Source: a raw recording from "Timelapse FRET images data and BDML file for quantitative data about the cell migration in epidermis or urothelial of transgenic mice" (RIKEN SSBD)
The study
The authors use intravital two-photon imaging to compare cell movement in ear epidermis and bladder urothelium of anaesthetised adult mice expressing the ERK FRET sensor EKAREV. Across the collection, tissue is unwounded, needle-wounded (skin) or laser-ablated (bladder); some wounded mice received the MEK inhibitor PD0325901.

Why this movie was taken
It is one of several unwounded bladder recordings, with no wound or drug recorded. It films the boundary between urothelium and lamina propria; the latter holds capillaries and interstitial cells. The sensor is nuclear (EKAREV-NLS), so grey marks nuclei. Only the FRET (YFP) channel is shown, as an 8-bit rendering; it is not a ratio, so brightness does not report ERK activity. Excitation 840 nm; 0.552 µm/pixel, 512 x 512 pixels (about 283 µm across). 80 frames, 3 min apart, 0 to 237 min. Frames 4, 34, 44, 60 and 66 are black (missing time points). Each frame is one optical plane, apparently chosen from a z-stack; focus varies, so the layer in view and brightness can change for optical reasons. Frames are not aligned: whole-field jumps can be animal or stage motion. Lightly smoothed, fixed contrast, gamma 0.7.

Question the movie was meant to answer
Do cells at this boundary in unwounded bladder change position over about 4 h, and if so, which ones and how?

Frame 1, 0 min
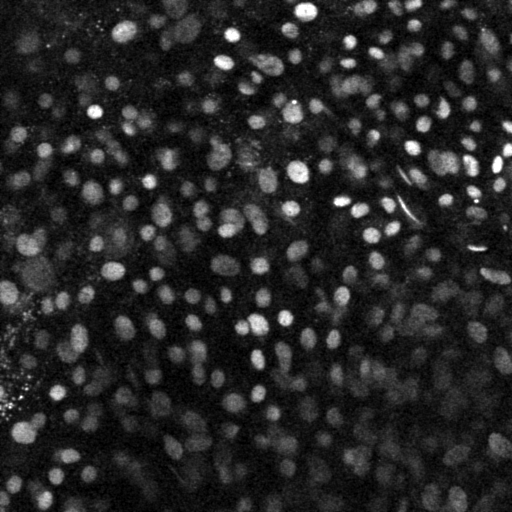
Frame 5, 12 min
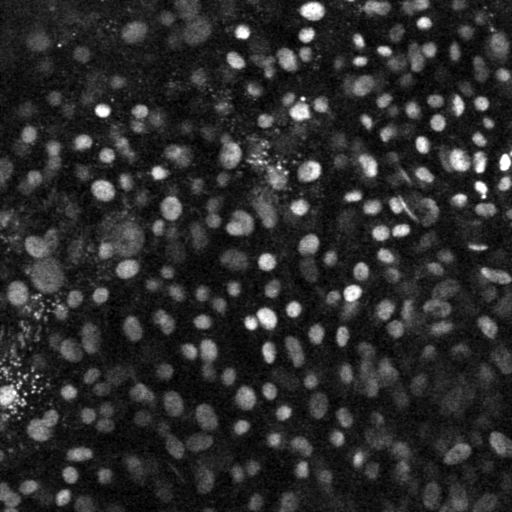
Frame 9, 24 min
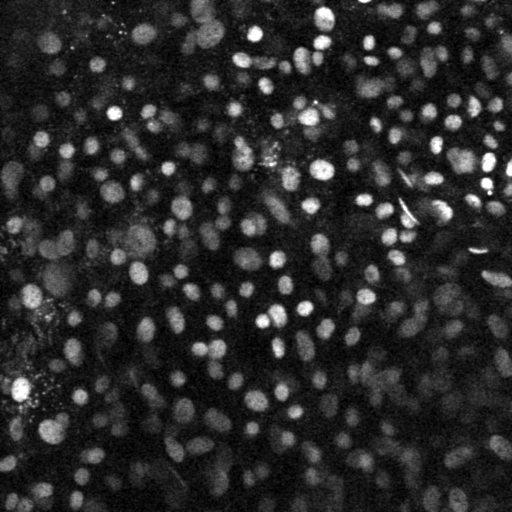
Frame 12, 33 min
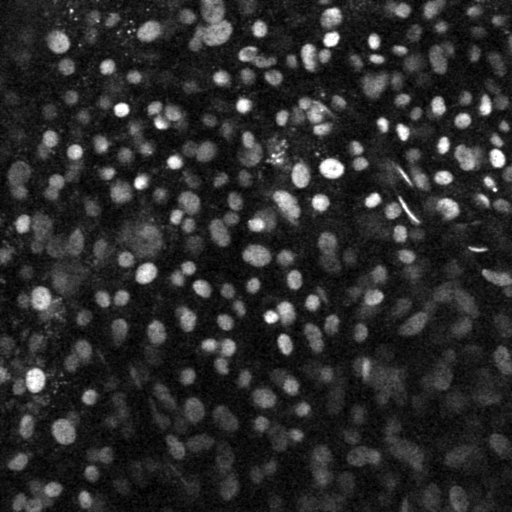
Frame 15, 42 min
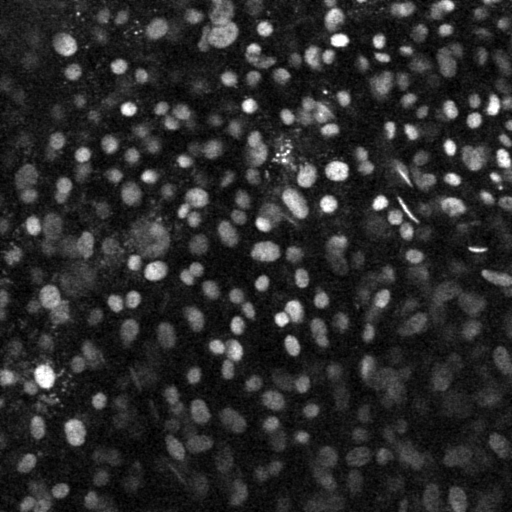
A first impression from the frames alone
In an unwounded bladder, the urothelium slides about 130 µm over a stationary lamina propria in 4 h. Frames: nuclei of the sheet advance together at about 0.45–0.6 µm/min while interspersed slivers and sharp ovals stay within about 1–2 µm. Stage or animal motion would carry both groups. Speeds look two-valued (moving or fixed), with few intermediates, so slip seems concentrated in a thin zone near the basement membrane rather than spread through the stroma. Knowledge: resting urothelium turns over slowly and is attached by basal adhesions, so slip over many cell diameters is unexpected. Inference: either basal cells crawl collectively, perhaps toward an unseen injury, or the epithelium has loosened and is being displaced. Two other unwounded recordings in the collection lacked comparable shear, so this may be specific to this preparation.

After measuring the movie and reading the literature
Bladder lining glides over its stationary support tissue
In one unwounded mouse bladder, most tracked lining nuclei travel together at about half a micrometre per minute past connective-tissue nuclei that stay put; the movement is real, its cause is untested, and it appears to be what the source figure was made to show.

Two tests that the mechanism needs could not be run: depth of slip relative to the basement membrane, and its driving force. The sliding itself is secure, in one movie.

Unaligned tracking gives 488 of 706 tracks moving at a median 0.53 µm/min, 189 fixed at 0.027 and 29 intermediate; among longer tracks the split is 271, 111 and 6 of 388. The fixed group includes the stromal slivers: 55 of 62 strongly elongated tracks are fixed and 1 moves. The moving group accumulates about 109 µm over 207 measured minutes, about 125 µm over the movie by extrapolation, against 3-5 µm for the fixed group. Kymographs, which need no tracking, show oblique and vertical traces in the same rows. Stage drift cannot do this. Focus or tissue level does change, so the sheet thins out of view, but single nuclei are followed for more than 90 µm. Track counts depend on linking rules and are not a census.

The sheet is coherent: divergence is near zero, and 62 neighbour pairs shift by a median 4 µm while travelling about 32 µm. It is not rigid: larger, brighter and more leftward nuclei move slightly faster (rho 0.14, 0.19, -0.18). Few intermediate speeds favour a thin slip zone, but one optical plane per time cannot place it.

Among other unwounded recordings, 0 of 3 show comparable sliding. The tracker is not blind there: imposed motion at this speed is recovered in 93-100% of tracks. Elongated and round nuclei move alike in two; the third has a late difference of about 0.11 µm/min in dim frames, possibly a weak case.

What drives the sheet is open. Active basal-cell gliding is my first choice, but passive displacement is a serious rival, because the group's earlier protocol used suction and distension (its use here is inferred). An unseen injury cannot be excluded.

It should not be called new. The file is named Figure 1H, urothelial motion tracking, and the probable paper is titled Gliding basal cell migration of the urothelium during wound healing. I could not read it. A review citing it, the nearest paper opened, says urothelial cells migrate faster than epidermal cells and that basal and umbrella cells do not differ significantly. I recall, unverified, that the abstract describes sheet gliding without a wound. Observation confirmed; sliding supported; cause undetermined; novelty low.

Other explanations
1. Stage or animal drift, about 0.01: would move both classes; fixed class 3-5 µm, moving class about 109 µm.
2. Focus sweeping through tilted or folded epithelium, about 0.03: focus or level does change, but single tracks last 45-66 frames and cross more than 90 µm with continuous kymograph traces. It can explain the sheet thinning out of view, and may bias which nuclei are sampled.
3. Tracking artefact, about 0.01: kymographs use no tracking; patch correlation gives 0.44-0.50 µm/min mean in x early; two classes persist without velocity prediction at 6 and 8 px, though the counts change.
4. Passive displacement of the sheet (distension, suction window, loosened epithelium), about 0.4 as cause: the group's earlier bladder protocol used about 20 kPa suction and 15-20 cm H2O pressure; that this movie used it is inferred. Steady speed and low divergence do not exclude it.
5. Response to an unseen injury outside the 283 µm field, about 0.2, overlapping active gliding: no wound is recorded; not testable here.

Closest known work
PMC6387119 (passages opened): nearest paper opened; review of the probable source. Same: urothelial cells on the lamina propria move faster than epidermal cells, with no significant difference between basal and umbrella cells. Differs: the only urothelial speed in the passages read is 10 µm/h after laser ablation; here about 32 µm/h without a recorded wound. Fixed stromal nuclei are not described in those passages. What is left as new relative to it: the two-class speed measurement and sliver immobility in this one movie, which the unread source may already plot.
PMC5112504 (passages opened): intravital bladder imaging with this kind of biosensor, suction window and distension; topic is stretch and ERK, no gliding in the passages read.
PMC7723264 (search abstract only): keratinocyte sheets bypass immobile hair follicles in scratch-wounded skin; different tissue, wounded.
PMC8548211, PMC9573968, PMC11386981 (keyword search of text): no matches.

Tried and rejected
Drift, focus sweep and tracking error as full explanations. My earlier claim of a near-rigid block with no detectable internal shear was withdrawn: speed correlates weakly with area, brightness and position. Dependence of speed on lateral distance to fixed nuclei: none. Slowing: fitted track speeds stay at 0.50-0.59 µm/min, while whole-field patch means fall from about 0.5 to 0.1-0.35 as fixed stroma fills the view, and raw per-frame medians also fall late. Tracker blindness as the reason for negative controls: rejected by imposed shifts. Source paper: not found.

